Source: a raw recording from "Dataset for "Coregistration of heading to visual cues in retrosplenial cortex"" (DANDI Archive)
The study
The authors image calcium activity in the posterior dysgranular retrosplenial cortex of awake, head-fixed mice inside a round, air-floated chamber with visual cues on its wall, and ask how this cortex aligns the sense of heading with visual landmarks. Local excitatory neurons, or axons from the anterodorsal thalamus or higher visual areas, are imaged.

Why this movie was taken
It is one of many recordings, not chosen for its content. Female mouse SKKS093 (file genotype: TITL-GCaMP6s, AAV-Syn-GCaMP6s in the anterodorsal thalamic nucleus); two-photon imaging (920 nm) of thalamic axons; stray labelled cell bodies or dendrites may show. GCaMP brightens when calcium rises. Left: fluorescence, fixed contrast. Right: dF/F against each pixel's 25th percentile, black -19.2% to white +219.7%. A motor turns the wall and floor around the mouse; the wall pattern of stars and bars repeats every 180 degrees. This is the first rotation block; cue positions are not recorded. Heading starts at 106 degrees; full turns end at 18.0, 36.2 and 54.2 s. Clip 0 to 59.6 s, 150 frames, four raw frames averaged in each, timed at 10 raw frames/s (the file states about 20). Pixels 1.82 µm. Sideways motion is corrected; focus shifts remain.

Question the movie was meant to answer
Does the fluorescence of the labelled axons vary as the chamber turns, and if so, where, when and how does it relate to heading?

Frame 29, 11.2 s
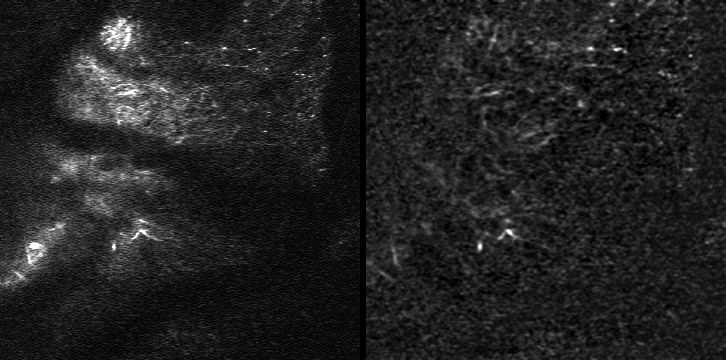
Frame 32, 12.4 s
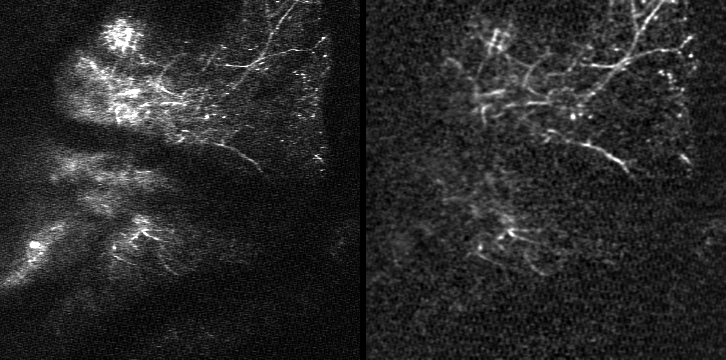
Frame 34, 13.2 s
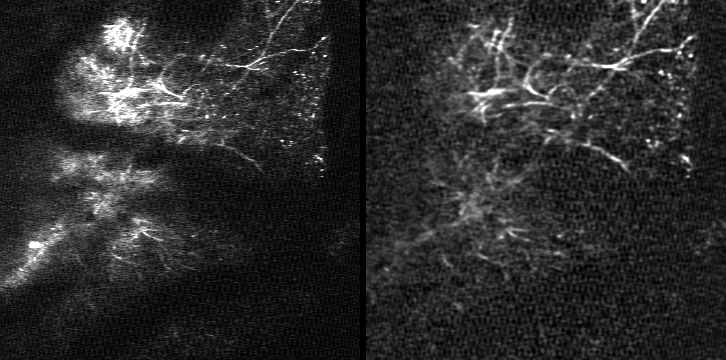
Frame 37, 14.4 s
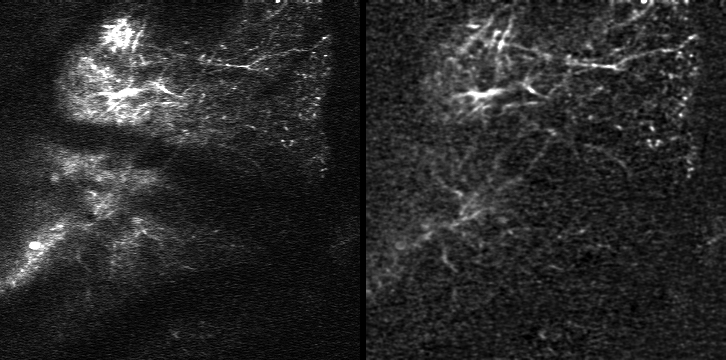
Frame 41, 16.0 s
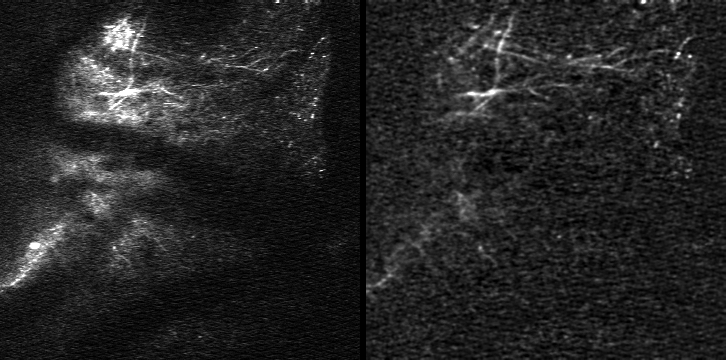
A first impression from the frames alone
A depth shift and an unusual co-activation fall near the same chamber angle in all three turns. The notes treat these events separately. Tissue texture changes at about 11.2 s, 29.4 s and 47.2 s, roughly 224, 225 and 220 degrees into turns one, two and three. In turn one the broad recruitment follows within about 1 s. In turn three a smaller wave starts with the shift. In turn two the patch falls below baseline while the rounded cluster and lower tissue brighten. The active axons differ each time, so this is not axon tuning. Inference: something tied to chamber angle, such as a wobble, a floor feature the paws meet, or a cue that startles the mouse, may move the brain and sometimes raise arousal. Such coupling would matter because a once-per-turn focus shift can imitate heading tuning. Shifts near 16, 20 and 58 s do not share this angle, and three events chosen afterwards could agree by chance.

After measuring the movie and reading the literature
Focus shifts do not recur at one angle
The imaged brain tissue does seem to slip out of focus a few times in this recording, but in the three turns available neither these shifts nor the one big burst of axon activity could be shown to come back at the same chamber angle.

The question is whether the tissue moves, and the thalamic axons light up together, at the same chamber angle on every turn. If so, a focus shift could imitate a heading signal. What would settle it could not be run: no z-stack, behaviour record, raw frames or later rotation blocks were available.

Of the three proposed shifts, one is firm, one probable and one not found. At 30.4-30.8 s the compact body and lower-left tissue brighten while the patch dims, and another movie of the same field contains a brief shift with the same map (r=0.76). That map is a template independent of this movie's activity. On it, 30.8 s scores 6.5-10.0 robust SD in all four analysis variants. The turn-one event at 10.8 s passes in three of four. At 47.2 s none passes, and a direction-free measure is also ordinary; what changes there is a few processes that brighten, which looks like activity. An injected shift of half the template would have been seen, but a weaker one might be missed.

Events of the same pattern fall elsewhere, at 304 and 78 deg, and in the second movie at 273 and, marginally, 26 deg. The peak in turn two is at 255 deg against 217 in turn one. The signed test finds no angle common to three turns (p=0.47; 222 deg, p=0.66). Two unsigned measures lean the other way without reaching significance (p=0.083; surrogate fraction 0.073).

The burst of co-active axons is large in one turn of three: 6.7% of tissue at 13.2 s, against about 1% elsewhere, with no turn-locking (p=0.84). It follows the 10.8 s event, but the larger 30.8 s shift is followed by no burst.

Some results cut against a simple account. Opposite-sign scores of -4.6 and -4.7 SD around the burst show that activity or baseline choice may produce weaker excursions. And in four of six movies the largest change falls 30.8-32.0 s into the clip, unlikely by chance (0.0006), although noticed afterwards. The images show displaced tissue, but a cause tied to clip time is not excluded. Four-frame averaging and rigid registration could blur or leave residual shifts; registration does not remove depth changes, and the choice of three events from one clip could create the apparent coincidence.

I conclude that irregular brain movement, inferred rather than observed, best explains the firm shift. Axial artefacts of this kind are known (PMC7318612). The passages read of the source paper do not report angle-locked movement, and a coupling to chamber angle is not supported here.

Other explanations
(1) Once-per-turn wobble or floor feature, about 5%. For: displacement at about 217-233 deg in two of three turns; turn-to-turn texture correlation 0.22, p=0.083, the highest of six movies; surrogate fraction 0.073 at 222 deg. Against: 0 of 4 variants in turn three, 0 of 4 heading passes in the same field, signed test p=0.47-0.66. A shift under about 0.3-0.5 of the template is not excluded.
(2) Startling cue that moves the brain and raises arousal, about 5%. For: 10.8 s comes about 1 s before recruitment. Against: no recruitment after the larger 30.8 s shift; active fraction not turn-locked, p=0.84.
(3) Something tied to clip time, about 10%. For: the largest texture change of 4 of 6 movies falls at 30.8-32.0 s, chance about 0.0006 for random times (noticed afterwards, one of the four peaks weak at 1.26x). Against: raw start frames differ (237 or 473) and displaced, defocused tissue is visible. Processing fault, or an event timed from rotation start, is not excluded; neither is an angle effect.
(4) Activity or baseline subtraction imitating shifts, about 5% for 30.8 s, perhaps 30% for 10.8 s; probably accounts for the change seen at 47.2 s.

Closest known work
PMC7318612 (opened), the nearest: axial shifts of several microns during locomotion alter bouton brightness and imitate calcium signals. Same concern; differs in visual cortex, vessel-based z tracking and no rotating chamber. Left as new: only a possible link to chamber angle, which found no support here. PMC10082791 (opened): source preparation, does not report it. PMC7906988 (opened): floating real-world track, lateral registration described in the passages read. PMC9770022 (not opened; abstract opening only): head-direction cells during rotation.

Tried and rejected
Tile-wise lateral displacement: about 1 pixel or less, no common signature. First three-turn window test returned NaN because of an empty bin, so its p=0.0 values are void; repeated in checks. Full-field correlation mixes activity with focus. An earlier tile script failed. My first draft called all four excursions independent of activity and the second movie's shift the only one there; the longer baseline and opposite-sign check did not bear that out, and both are narrowed.

